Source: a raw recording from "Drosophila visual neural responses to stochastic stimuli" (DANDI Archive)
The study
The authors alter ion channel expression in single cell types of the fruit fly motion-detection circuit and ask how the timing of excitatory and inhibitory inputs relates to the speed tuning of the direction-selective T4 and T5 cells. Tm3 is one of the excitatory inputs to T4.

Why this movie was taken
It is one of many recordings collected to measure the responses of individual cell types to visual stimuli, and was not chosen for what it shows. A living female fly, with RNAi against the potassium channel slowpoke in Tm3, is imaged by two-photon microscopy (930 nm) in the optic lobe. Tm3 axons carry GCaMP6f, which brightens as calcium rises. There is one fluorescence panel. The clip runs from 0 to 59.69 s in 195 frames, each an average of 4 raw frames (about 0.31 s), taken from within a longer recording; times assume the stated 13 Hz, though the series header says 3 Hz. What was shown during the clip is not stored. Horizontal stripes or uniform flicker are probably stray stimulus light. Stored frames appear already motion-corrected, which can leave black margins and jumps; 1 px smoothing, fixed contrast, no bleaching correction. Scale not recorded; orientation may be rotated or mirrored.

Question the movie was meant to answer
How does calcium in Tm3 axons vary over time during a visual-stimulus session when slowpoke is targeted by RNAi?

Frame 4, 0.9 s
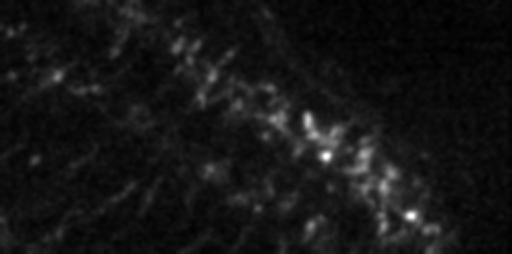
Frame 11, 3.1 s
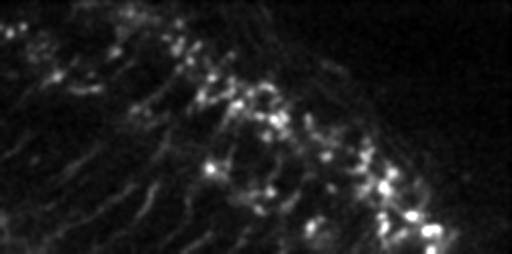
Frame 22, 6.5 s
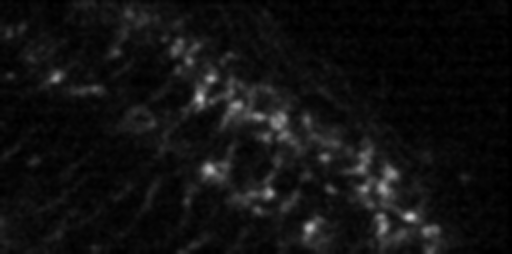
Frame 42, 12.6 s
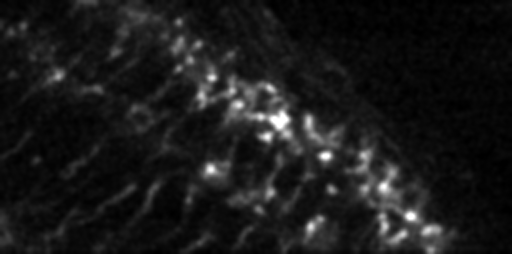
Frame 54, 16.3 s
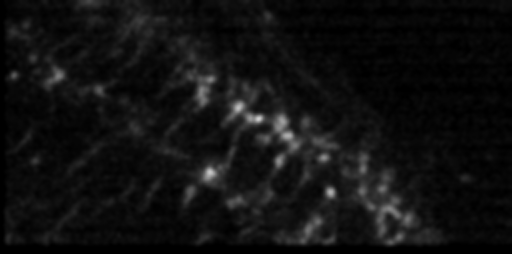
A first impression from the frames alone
Neighbouring Tm3 terminal groups follow the stimulus with different kinetics: a fast, fluctuating group beside a slower-building, sustained cluster. Seen: at 0.9 s and again at 51.1 s the elongated swelling, V-shaped arbor and round terminal are already bright while the adjacent cluster is modest. From 0.9 to 1.5 s parts of the cluster brighten as the elongated swelling and arbor begin to fade. At 4.9, 15.1, 44.3 and 54.5 s the V-arbor group is dim while the cluster stays strong; when the background is brighter (33.8, 45.8, 52.3-52.6 s) the group is brighter again. The notes conclude that no fixed column order exists, but this local difference recurs in several cycles. Inference: neighbouring columns may see different luminance sequences, or terminals may differ in temporal filtering (input mix, inhibition, calcium channel or BK density, partial RNAi). Filtering differences within one cell type would matter for the timing of T4 excitation. Caveats: the cluster saturates the display, which hides its fluctuations, and small focal shifts change outlines.

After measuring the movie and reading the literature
Neighbouring same-type fly neurons differ in response speed
In one living fly's visual system, a small patch of Tm3 nerve endings usually rose earlier and flickered more strongly than the bright endings beside it, in up to six of six response periods, but it is untested whether the cells differ or simply saw different light.

The tests that would settle the cause, the stimulus record, per-column receptive fields, uniform flicker and a control genotype, cannot be run here. Among those that could, one cross-fly match was negative and a single-filter model failed. What follows is a confirmed difference with an untested cause.

Tm3 cells carry light-increment signals to T4 motion detectors. In this fly a small group of Tm3 terminals (swelling, V-shaped arbor, round terminal) behaves as a unit (r 0.97-0.98) and differs from the cluster beside it; an unsupervised decomposition isolates the same patch. With clipped pixels removed, its fast fluctuations exceed the cluster's in 6 of 6 cycles, it is front-loaded in 5 of 6, and it decays faster in 6 of 6. Against other neighbours the picture is graded: decay is faster in only 4 of 6 cycles for two ROIs and not for R2. The excess follows stray light for 3 of 5 comparison ROIs, not for R or R2.

Could the data preparation create it? The movie is a 60 s excerpt, each frame averaging four raw frames (0.31 s), smoothed and motion-corrected. Averaging blurs fast responses but applies equally to neighbours, so it hides rather than creates a difference. It does limit kinetics, so the time constants are rough. A single optical plane mixes terminals in depth, and slow focal change could contribute. The effect persists in low-shift frames (0.23 against 0.134), and motion regressors remove 8% of the residual.

Is it stimulus-driven? Population activity in rec_15982214 matches this movie at r 0.90 at a one-frame offset, and rec_15982166 at 0.78, close to their raw-frame offsets, implying a shared sequence (inference). V-like patches appear beyond chance in rec_15982214 by one of two statistics (1/184; 17/184) and not in rec_15982166 (20/93; 12/93). rec_15982319 is positive (0/118; 4/118), with less certain alignment and a weak fast component.

Filtering is favoured, modestly. Smoothing V approximates the cluster, but the distant population predicts V only to R2 0.75-0.77, against 0.91-0.96 elsewhere. Nonlinear adaptation, local luminance or calcium handling must add something. Local timing differences recur in 4 of 5 other movies, including three cacophony-RNAi flies, so nothing points to slowpoke.

The source paper was unavailable. The nearest paper opened, PMC10882054, reports temporal variability within Tm9; a possible Tm3 example is what remains new. It is worth a check in the full-rate deposited data.

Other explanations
1) Different luminance histories in neighbouring columns, about 30%. For: V is poorly predicted from the distant population; the patch is compact. Against: V excess tracks global stray light; decay after the flicker is faster than the cluster's in 6 of 6 cycles. Decisive test (stimulus file, receptive fields, uniform flicker) cannot be run.
2) Calcium handling, GCaMP level, compressive indicator saturation, terminal volume or layer, about 20%. For: decay differs; slower ROIs include bright compact terminals. Against: the bright round terminal behaves like V. Not separable here.
3) Patchy slowpoke knockdown as cause, at most 5%, counted within filtering. Cacophony-RNAi flies also show local timing differences (3 of 3 opened); no control genotype, so untested.
4) Motion, focus, stray light or clipping, about 5%: effect persists in low-shift frames and unclipped pixels. Slow focal change (PC2) is not fully removable.

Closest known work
PMC10882054 (opened, passages), nearest: Tm9 varies in receptive field size and temporal response, with heterogeneous inputs; Tm1 and Tm2 kinetics described as similar across columns. Same: temporal variability within one medulla cell type. Differs: Tm9, OFF pathway. Left as new: a possible Tm3 example, one patch in one slowpoke-RNAi fly.
PMC12957902 (opened, passages): review of functional heterogeneity within fly visual cell types, chiefly Tm9; the Tm3 passage concerns cell number.
PMC12672718 (opened, passages): model and replotted data with Tm3 as one transient type; no within-type heterogeneity matched.
PMC4205119 (opened, passages): fish bipolar terminals of different volume, even in one cell, differ in gain and kinetics. Same: terminal-level filtering; differs: organism and cell.

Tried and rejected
Clipping, stray light and registration motion as full causes. PC2 as the effect: attributed to focus or motion (inference). A single linear filter of the distant population: fails; quadratic terms do not help. Slowpoke-specificity: not supported. No consistent retinotopic or layer arrangement in four lag maps. Cross-fly match in rec_15982166: negative. rec_15982314 gave 0/140 by both statistics but its alignment is a tie between two offsets (-45 and 53), so it is not counted. Row-position slope of lag is small in the main movie (-10 ms) but up to -344 ms elsewhere, so neighbour comparisons there may partly reflect depth or layer.

